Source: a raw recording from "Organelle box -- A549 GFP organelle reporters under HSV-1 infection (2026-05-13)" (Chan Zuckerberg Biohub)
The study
Live A549 human lung adenocarcinoma cells, each well carrying one of eight GFP-tagged organelle markers, are filmed uninfected or with mCherry-tagged herpes simplex virus 1 (HSV-1) at MOI 3. The collection records organelles, cell shape, nuclei and virus signal together over time.

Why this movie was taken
It is one of 15 infected fields (well C3) for the COG8 marker; 9 uninfected fields (well D3) are the control. Nobody chose it for what it shows. Top left: GFP-COG8, a Golgi apparatus marker, maximum projection that may not span the whole cell depth. Top right: label-free phase reconstructed from brightfield, one plane. Bottom left: the virus's mCherry, which fills infected cells, one plane. Bottom right: Hoechst (DNA), one plane. Spinning-disk confocal, 0.352 µm per pixel; 8 frames at 0, 3, 6, 9, 12, 15, 18 and 21 h after virus was added. Cells can move, divide or detach unseen between frames. Fluorescence is reduced in size, shown at gamma 0.7 with fixed contrast, and can saturate. Bleaching, drift and focus are uncorrected. Fields of one well may overlap and are not independent replicates.

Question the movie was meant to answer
Do the COG8 signal, cell shape, nuclei and virus signal change over 21 h after virus is added, and if so when and in which cells?

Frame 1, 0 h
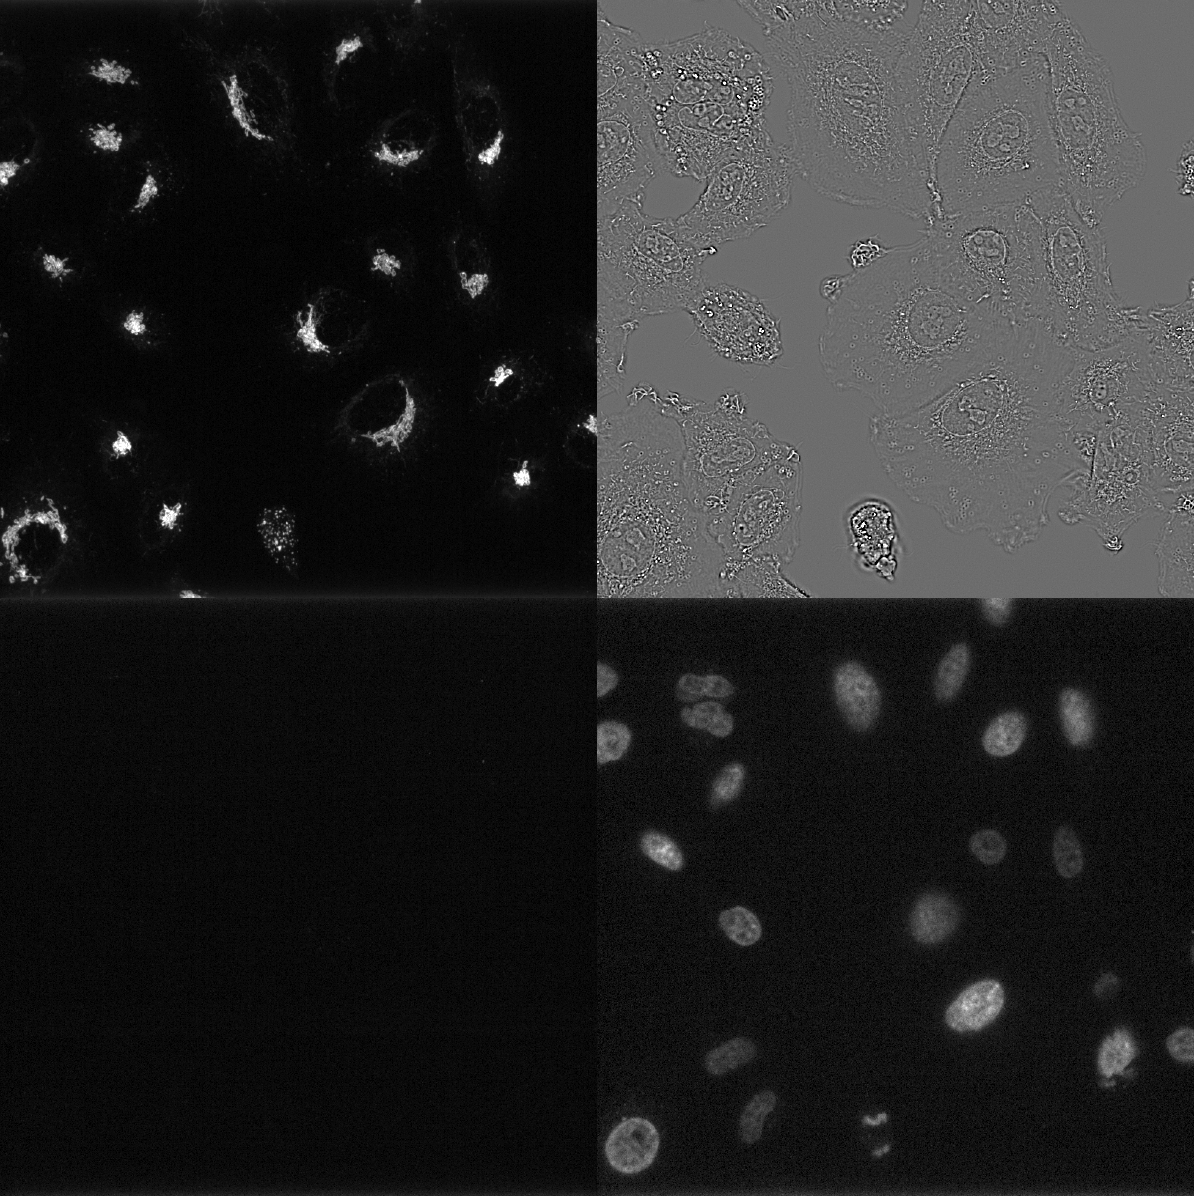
These A549 lung carcinoma cells are spread and attached, with room between them, and their secretory pathway looks intact. COG8 belongs to the COG complex, which tethers vesicles recycling between Golgi cisternae and so keeps glycosylation enzymes in place. In interphase, microtubules normally gather Golgi stacks beside the centrosome. Here most cells hold GFP-COG8 in one compact cluster next to the nucleus, while the largest cells stretch it into a crescent along the nuclear edge.

One rounded cell shows normal Golgi disassembly: its DNA has separated into two condensed sets, as in anaphase, and COG8 is scattered in puncta. Dispersed COG8 alone therefore cannot be read as viral damage. The other nuclei are mostly smooth ovals with visible nucleoli in phase, though a few are lobed and one has small DNA fragments beside it, so some irregularity precedes any viral effect.

HSV-1 is known to deliver its genome to the nucleus, replicate there and acquire its final envelope from trans-Golgi or endosomal membranes, often fragmenting the Golgi. The experiment asks when, and in which cells, this happens. No cell has detectable mCherry yet, as expected before viral gene expression; this does not show which cells virus has reached.

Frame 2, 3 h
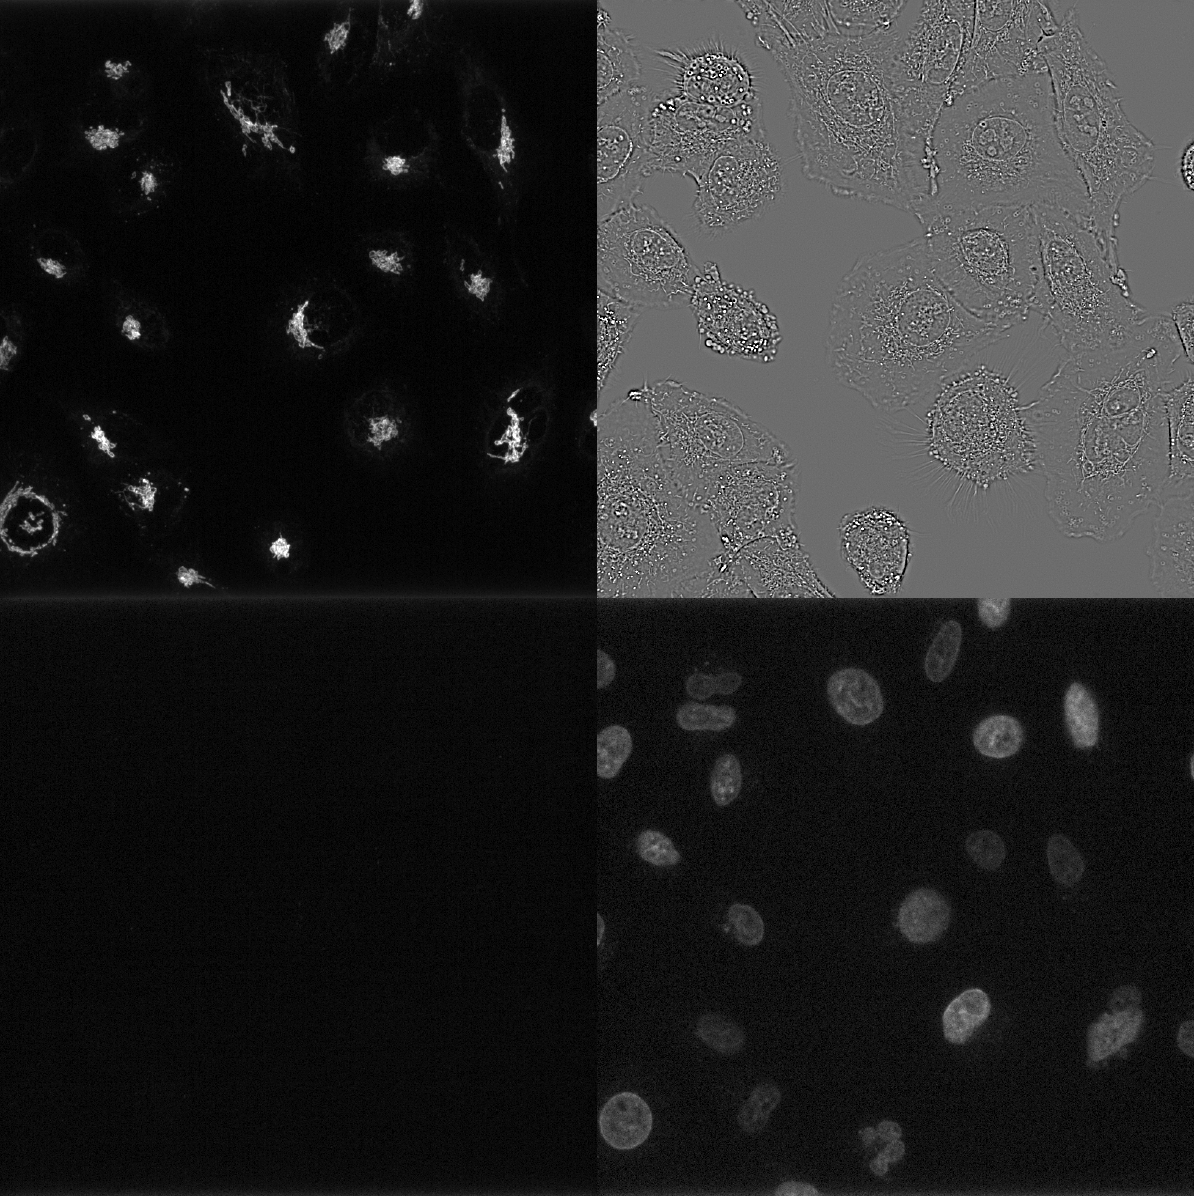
The Golgi is still intact and remodelling, with no viral mCherry detectable in any cell. Absent reporter does not exclude early infection, because HSV-1 begins gene expression before a fluorescent protein accumulates and matures.

The dividing cell has left mitosis: its scattered COG8 puncta have gathered into one compact cluster, as expected when microtubules recollect Golgi membranes. But no daughter pair is visible; one rounded cell holds a cluster of nuclear lobes, so the earlier anaphase-like figure probably ended in faulty segregation or failed cytokinesis.

Two attached cells have retracted, leaving fine retraction fibres: a large, spread one, whose COG8 crescent has condensed into a cluster, and the top cell of the upper-left group, now nearly a ball. Lost adhesion could be early viral rounding, stress or ordinary motility. An upper-right crescent also compacted while its cell stayed spread. In HSV-1-infected fibroblasts the Golgi compacts before it fragments (PMC7948757), but compaction alone does not identify infection. On the right, two COG8 clusters gave way to one elongated network beside adjoining nuclei; fusion is possible, but so are overlap and movement.

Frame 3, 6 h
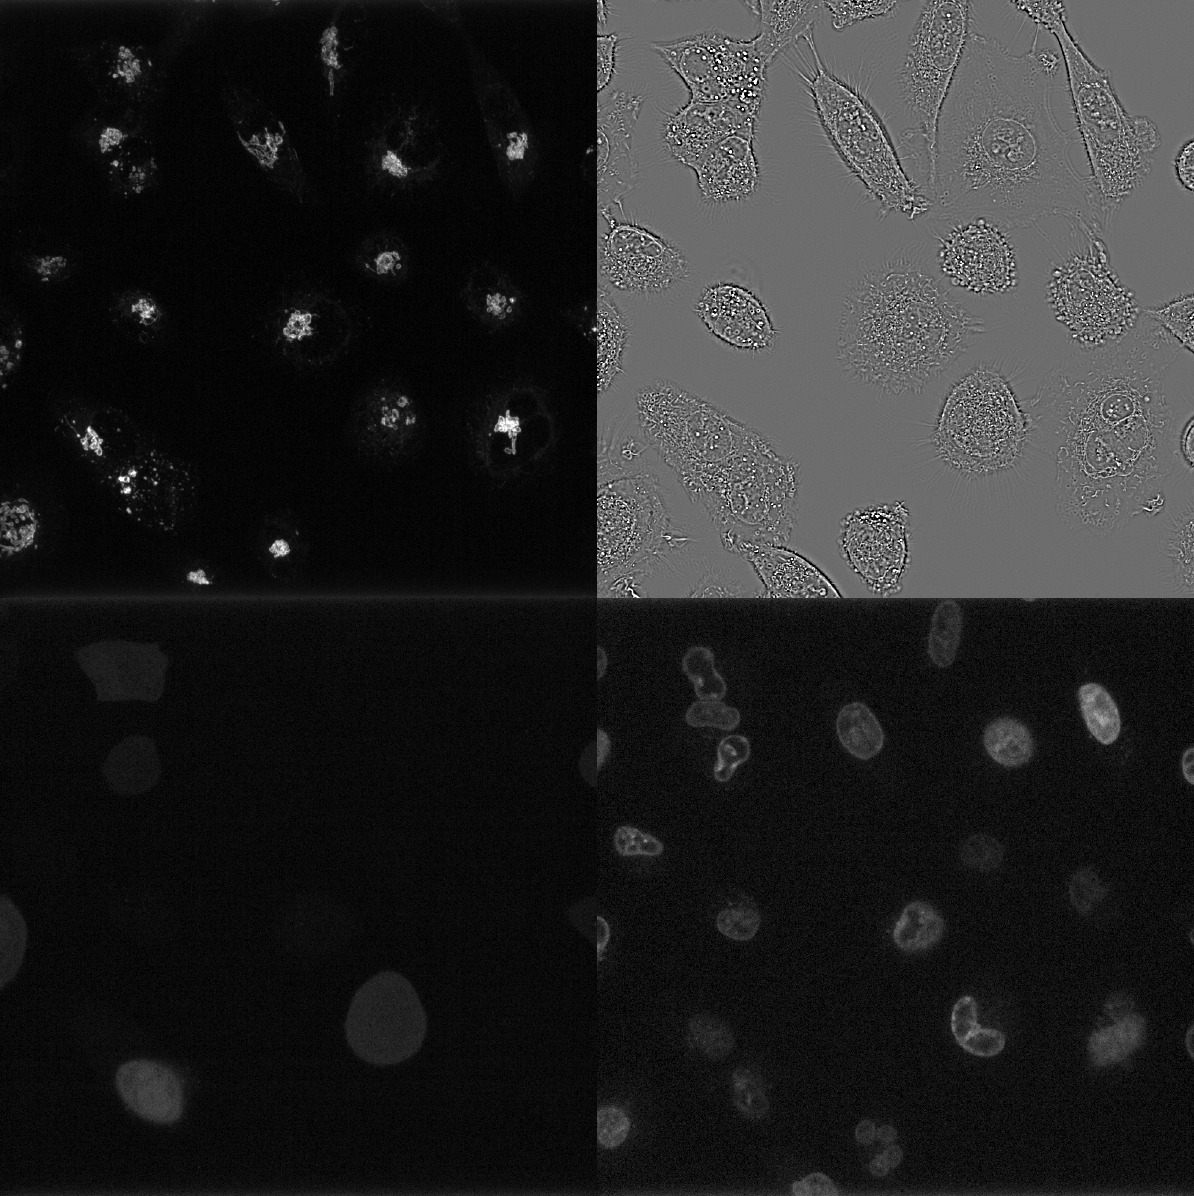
HSV-1 gene expression is now detectable, and infected cells are changing inside and out. mCherry appears clearly in seven cells, three of them cut by the field edge, and unevenly, with one far brighter, probably because infection started or progressed at different times.

In that brightest cell, the compact Golgi has broken into COG8 puncta spread through the cytoplasm. The cell that retracted by 3 h is now mCherry-positive, so its rounding was probably early viral effect. Its COG8 cluster has opened into separate ring-like bodies, suggesting swollen or vesiculated cisternae. Its nucleus has become deeply indented, with DNA lining the rim around a dim interior; some other mCherry-positive nuclei look similar. This fits viral replication compartments pushing host chromatin outward, though they are unlabelled here.

Many cells with little or no mCherry have also retracted. The central one, barely positive, already has ring-like COG8, though still gathered in one cluster, and a hollowed nucleus. The reporter may lag these changes. Uninfected fields instead spread to cover more of the dish by this time, so exposure to virus is a likelier cause of the retraction than routine handling.

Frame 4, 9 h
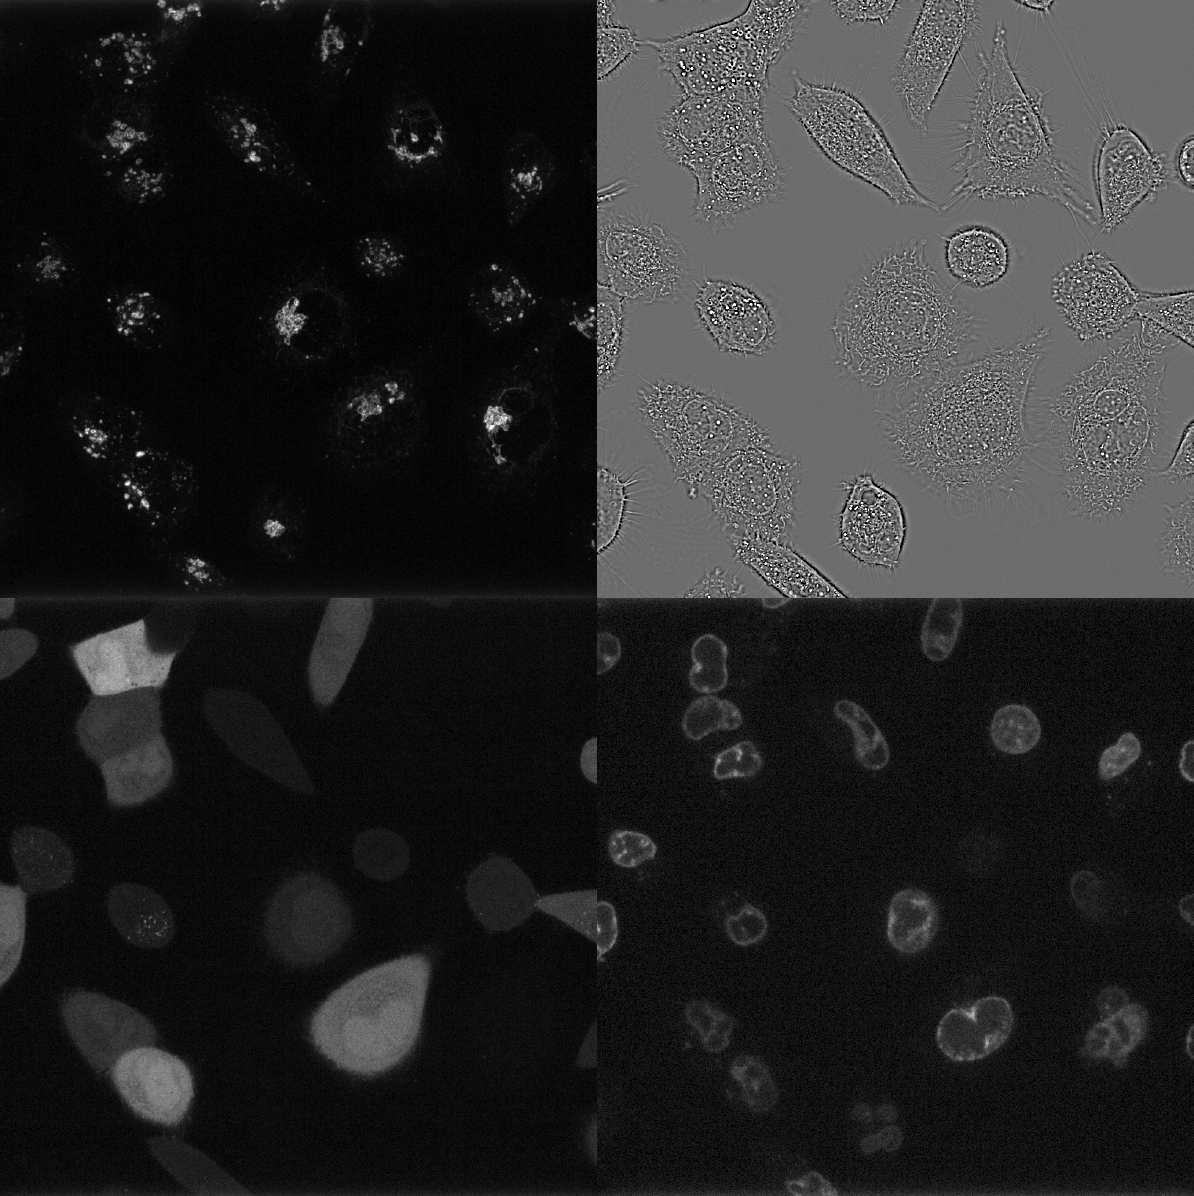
HSV-1 gene expression has spread from seven clearly positive cells to most of the field, and mCherry has risen steeply in the cells already positive. The synchrony suggests the original inoculum reached many cells and their programmes ran at different speeds, though early cell-to-cell spread is possible.

Golgi breakup broadly follows the reporter: in the upper-left cluster, the spindle cell and several small cells, COG8 has loosened into puncta, while two mCherry-negative cells, the post-mitotic one and a large one with clustered nuclear lobes, keep it compact. The two upper-right cells are also negative, yet as they retract one has COG8 ringing its nucleus and the other a looser cluster.

Cells also differ in how long the Golgi holds. In the central cell, COG8 stays in one cluster about 4 µm in radius even as mCherry rises, whereas in the large teardrop-shaped cell the ring-like bodies have spread slightly further apart. The teardrop cell has respread, so its earlier rounding was not lasting viral detachment. Its nuclear outline has grown by about half, with DNA at the rim and mCherry filling the interior, consistent with expanding replication compartments. Two dim cells contain mCherry puncta of unknown identity, lying mostly over the nucleus in the oval one.

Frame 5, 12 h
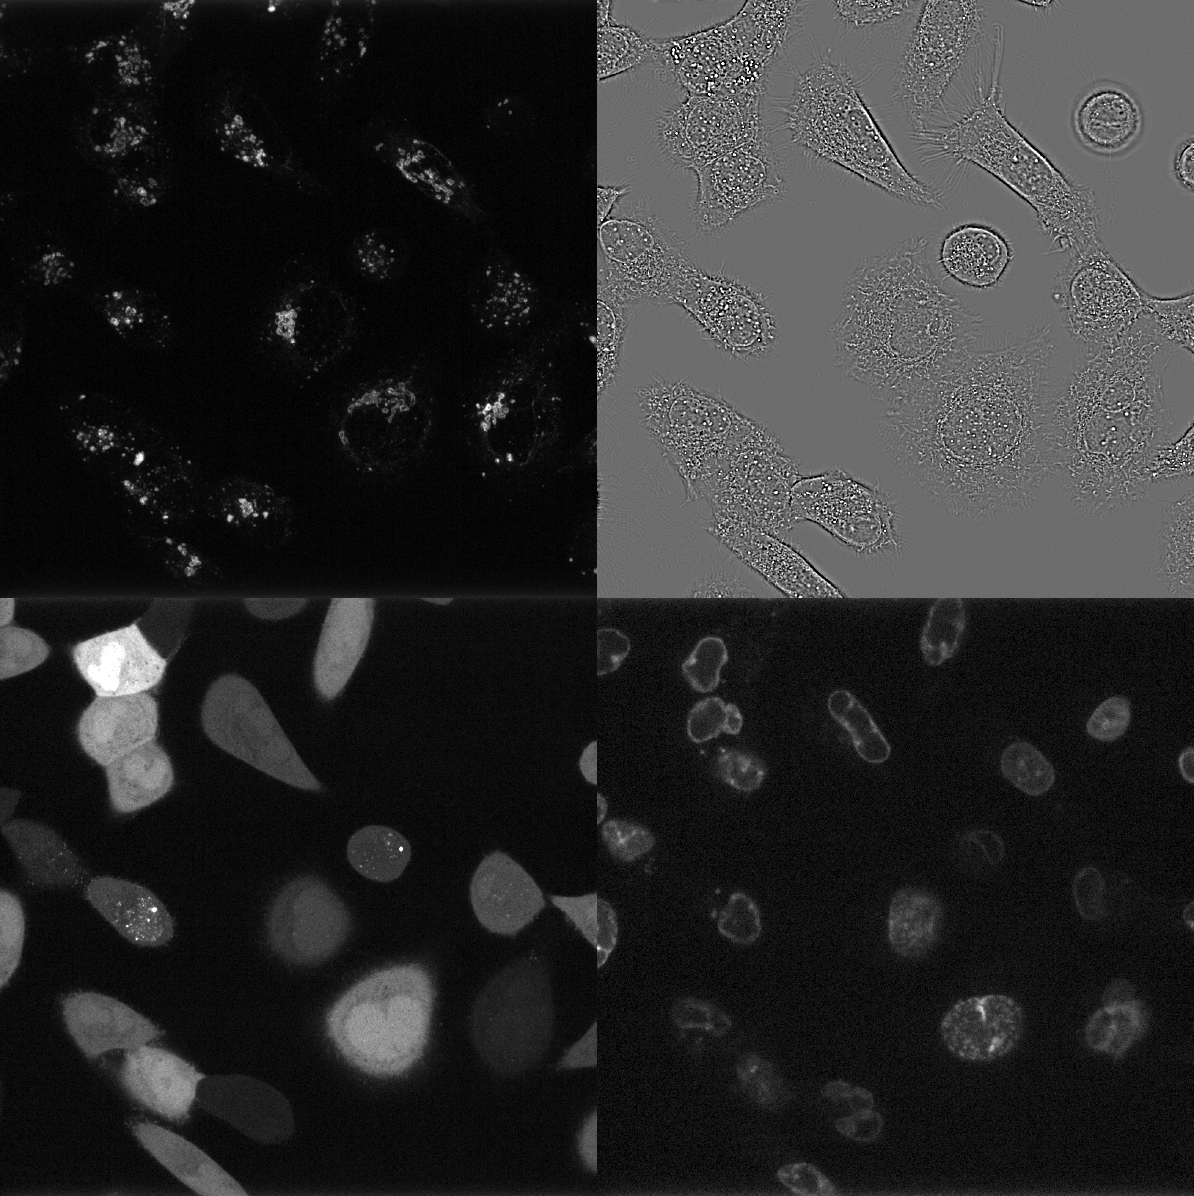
Infection is reaching the late starters, and the Golgi opens as they switch on viral genes. The two cells that were negative with compact COG8 at 9 h are now dimly mCherry-positive. In the smaller, post-mitotic one the cluster has loosened into puncta; the large cell with clustered nuclear lobes has only begun to shed puncta. In the teardrop cell, COG8 has started to extend along the nuclear edge. Breakup therefore accompanies early reporter expression in some cells, although the central cell still keeps its cluster.

In advanced cells, mCherry is accumulating in the nucleus, most strongly in the top cell of the upper-left cluster. The teardrop cell's chromatin rim now looks mottled, perhaps because the plane grazes the nuclear surface. mCherry puncta have brightened in the oval cell, nearly all of them over its nucleus, and have appeared in the small round one, some in its cytoplasm. Nuclear assemblies are likelier than lysosomes in the oval cell, though one plane cannot exclude vesicles pressed against the nucleus.

Two upper-right cells remain negative. One has stretched, with COG8 strung along its nucleus. The other has rounded up with only faint COG8 puncta, possibly entering mitosis, though its oval DNA does not prove it.

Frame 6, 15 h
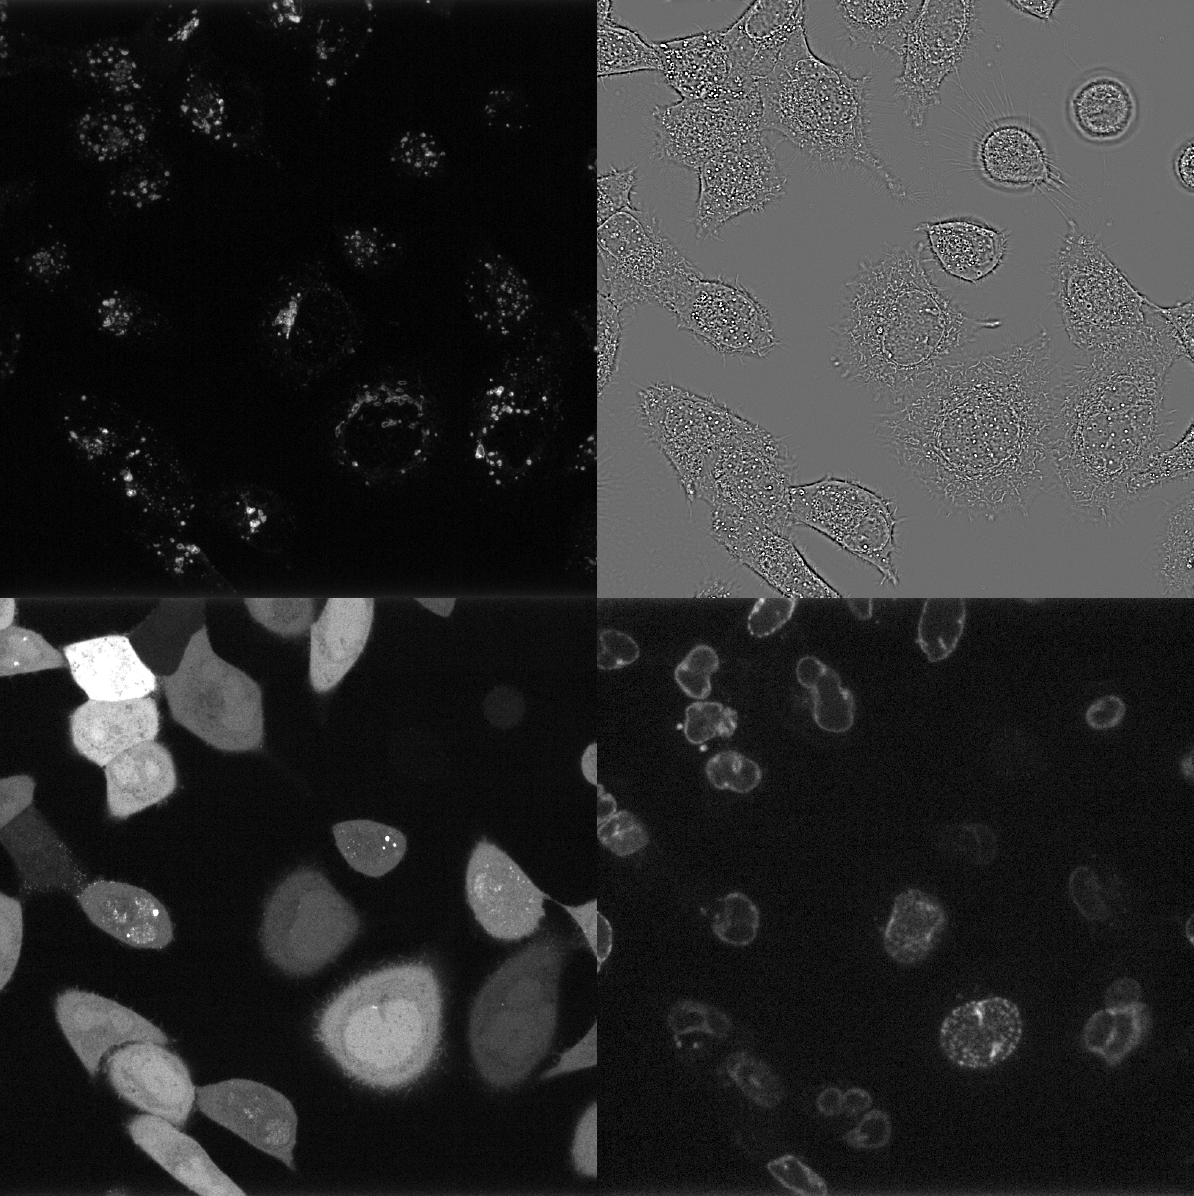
Infection is now reaching the last upper-right holdouts while the Golgi gives way in cells that had resisted. The large cell with clustered nuclear lobes has gained mCherry, and its COG8 cluster has split into bodies around the nucleus. In the teardrop cell, COG8 now forms a broken ring around the nucleus, possibly because microtubule anchoring at the centrosome has weakened; HSV-1-infected fibroblasts lose the centrosome as their Golgi fragments (PMC7948757). Its DNA is granular throughout, with bright mCherry between. The central cell still keeps its compact cluster.

Rounding remains a poor clock: the spindle cell has respread, and the small round cell has drawn out slightly. The stretched upper-right cell has instead rounded, scattering COG8 with almost no mCherry; its nucleus has left the focal plane, so dim reporter may be missed. Its rounded neighbour is faintly positive with rim-like DNA, making infection likelier than the mitosis I suggested.

mCherry granules now overlie nuclei in at least three cells, which widens the case for nuclear assemblies, though some lie outside the nucleus and one plane cannot exclude perinuclear vesicles.

